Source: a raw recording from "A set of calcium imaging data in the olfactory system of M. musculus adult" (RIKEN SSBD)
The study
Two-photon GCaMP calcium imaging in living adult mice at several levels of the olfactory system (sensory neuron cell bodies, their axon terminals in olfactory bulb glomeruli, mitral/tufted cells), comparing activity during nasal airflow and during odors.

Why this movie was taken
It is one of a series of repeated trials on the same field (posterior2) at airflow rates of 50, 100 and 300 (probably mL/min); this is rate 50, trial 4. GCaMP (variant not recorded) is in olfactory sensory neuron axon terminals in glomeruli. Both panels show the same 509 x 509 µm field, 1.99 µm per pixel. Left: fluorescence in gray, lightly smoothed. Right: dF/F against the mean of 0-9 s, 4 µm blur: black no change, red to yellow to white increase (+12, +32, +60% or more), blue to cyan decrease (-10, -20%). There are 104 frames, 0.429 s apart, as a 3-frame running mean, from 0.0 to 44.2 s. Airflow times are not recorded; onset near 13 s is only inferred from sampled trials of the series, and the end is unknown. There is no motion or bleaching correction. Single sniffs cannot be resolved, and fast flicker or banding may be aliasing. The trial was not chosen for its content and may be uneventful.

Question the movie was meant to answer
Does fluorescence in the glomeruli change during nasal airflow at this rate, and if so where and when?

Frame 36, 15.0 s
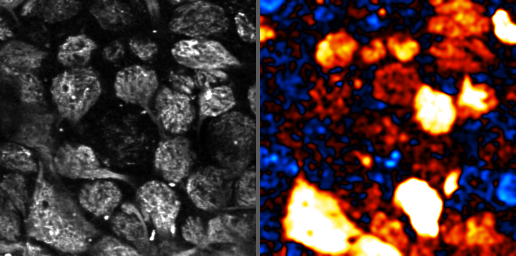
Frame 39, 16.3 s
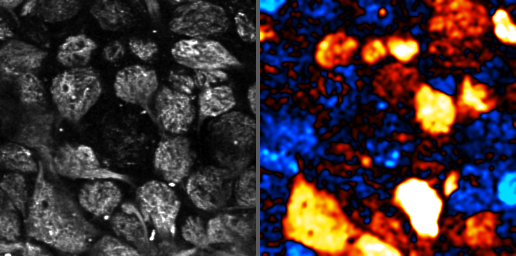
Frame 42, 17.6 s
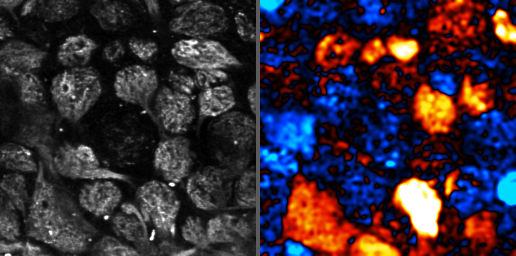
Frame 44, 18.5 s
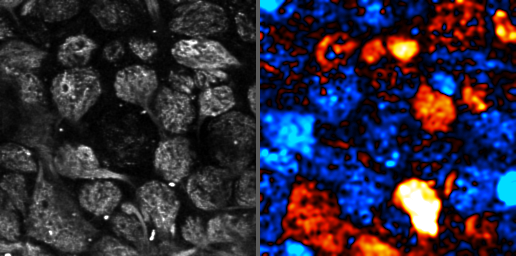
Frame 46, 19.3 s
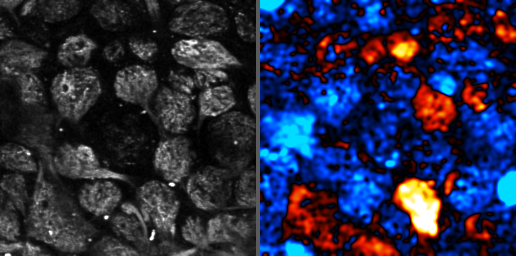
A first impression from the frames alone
A nearly featureless haze behaves as a sharply bounded, strongly suppressed unit. Seen: the gray image shows only smooth haze here, yet the decrease has straight, sharp edges, deepens from about 16 s to about 40% below rest, holds, and starts recovering near 24-25 s. The function map therefore outlines a unit that the anatomy hardly shows. Inference: it may be a glomerulus just out of focus, or a sheet of incoming axons. If it is axons before their terminals, the dip would favor reduced firing from the nose over inhibition confined to terminals. A dip this large also implies considerable calcium-dependent fluorescence at rest.

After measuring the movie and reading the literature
A faint patch dims during nasal airflow
When air flows through a mouse's nose, one faint, angular patch of smell-nerve fibres dims by roughly a fifth to two fifths and then recovers, clearly in 5 of the 6 trials examined, all from one field of view.

What could not be tested comes first. There is no z-stack, vessel channel, calcium-insensitive channel, drug or movie without airflow, so cause and site remain open. Everything below concerns one patch in one field.

Olfactory sensory neurons send axons to the olfactory bulb, where axons with the same receptor gather into a glomerulus. Nasal airflow lights up several glomeruli from about 13 s. The first reader saw that a hazy patch does the opposite, and this is correct: it dims from 15.9 s, stays low at 19-24 s and is half recovered by 29 s. In the gray panel the fall is 39%; the worst same-size box before the stimulus is -14%. The colour panel, with its detector offset left in, gives about half (ratio 0.53), so the size is 20-40%.

The box-like outline invited suspicion of an artefact. But the edges follow tissue drift between trials, motion within the trial is 0.25 pixel or less, and a 1.3 s running mean cannot make so long a dip. Bright and dim parts scale by the same factor, 0.60 (r 0.987), and the fine texture remains (r 0.93). This is one functional unit. The anatomy shows it better than claimed: brightness steps mark the top and right edges.

A clear dip occurs in 5 of 6 movies: all four at rate 50 and the one at 100. At rate 300 it is only 8%. I first took this as a possible effect of rate. The check weakened that: resting brightness of the patch was lowest in that movie. Across the six movies the baseline varies from 0.093 to 0.144, whereas the level during airflow stays at 0.078-0.090. The patch may fall to a fixed floor, as if ongoing activity were withdrawn. This is post hoc, and another suppressed region, at the right edge, keeps a constant ratio instead.

The best explanation is a fall in resting calcium in a dim glomerulus or axon sheet. That resting calcium fluorescence is considerable follows if the change is calcium, which was not tested. The fall is about as fast as the decay of an active neighbour. The adjacent axon bundles do not dip, but may serve other glomeruli, so nose and presynaptic inhibition cannot be told apart. A thin vessel is unlikely but not excluded.

Inhibited OSN glomeruli and glomerulus-specific resting activity are already reported (PMC7335155; PMC13116878). The probable source paper could not be read; the file name suggests Figure 1D. This is a sound, modest new case of a known kind.

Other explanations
1) Vessel dilation or absorption above the patch (about 0.07). For: a shadow also scales light by one factor, and no vessel channel exists. Against: borders match GCaMP brightness steps and adjacent haze changes by 0 to -0.07. My earlier argument from rate 300 is weaker now, since its baseline was already low.
2) Focus or motion (about 0.03). Against: shift 0.25 px or less, texture r 0.93. Axial motion was not measured directly.
3) Detector or display artefact (under 0.02). Against: edges move with tissue.
4) Axon sheet, not glomerulus (about 0.25, compatible with a real calcium fall). For: haze, and the tapering tail dips -0.28. Against: sharp borders. The two adjacent bundles do not dip, but may serve other glomeruli.
5) pH or other calcium-independent change (about 0.05): untested.
6) Peripheral suppression versus presynaptic inhibition: undecided. A small rise precedes the dip (up to +0.14) and may be scattered light; my surround subtraction failed because it over-subtracted.

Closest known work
Nearest opened: PMC7335155, OSN glomeruli in OMP-GCaMP3 mice, reports inhibitory responses, more easily detected in glomeruli than in cell bodies. Same: decreases in OSN axon calcium. Differs: odors, not airflow; no hazy unit. Left as new: only this airflow case and the possible fixed floor.
PMC13116878 (opened): stable glomerulus-specific resting activity, driven in part by OSN spiking and airflow, which allows graded decreases. Differs: Twitch-2B basal maps, not airflow-evoked dips.
PMC8059884 (opened): suppressive mitral/tufted calcium responses nearly always come with suppressed glutamate input. Differs: odors, postsynaptic reporters.
PMC9352350 (opened): OSN odor maps; passages read do not address decreases below baseline.
Cited in PMC7335155, not opened: Inagaki et al. 2020; Wachowiak 2005; McGann 2005.

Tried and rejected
Detector-fixed box: rejected. Motion: rejected. Bleaching: rejected. Running mean as cause: rejected. General darkening: rejected, adjacent haze -0.05 in 50_4. Defocus as full cause of the haze: weakened. Uniqueness: rejected. Rate-specific suppression: narrowed, because low baseline explains the rate-300 result as well. Axon-bundle test of site: uninformative. Surround subtraction: failed, the surround box was nearly as bright as the patch. First mask average included a neighbouring glomerulus and was replaced by a core box.

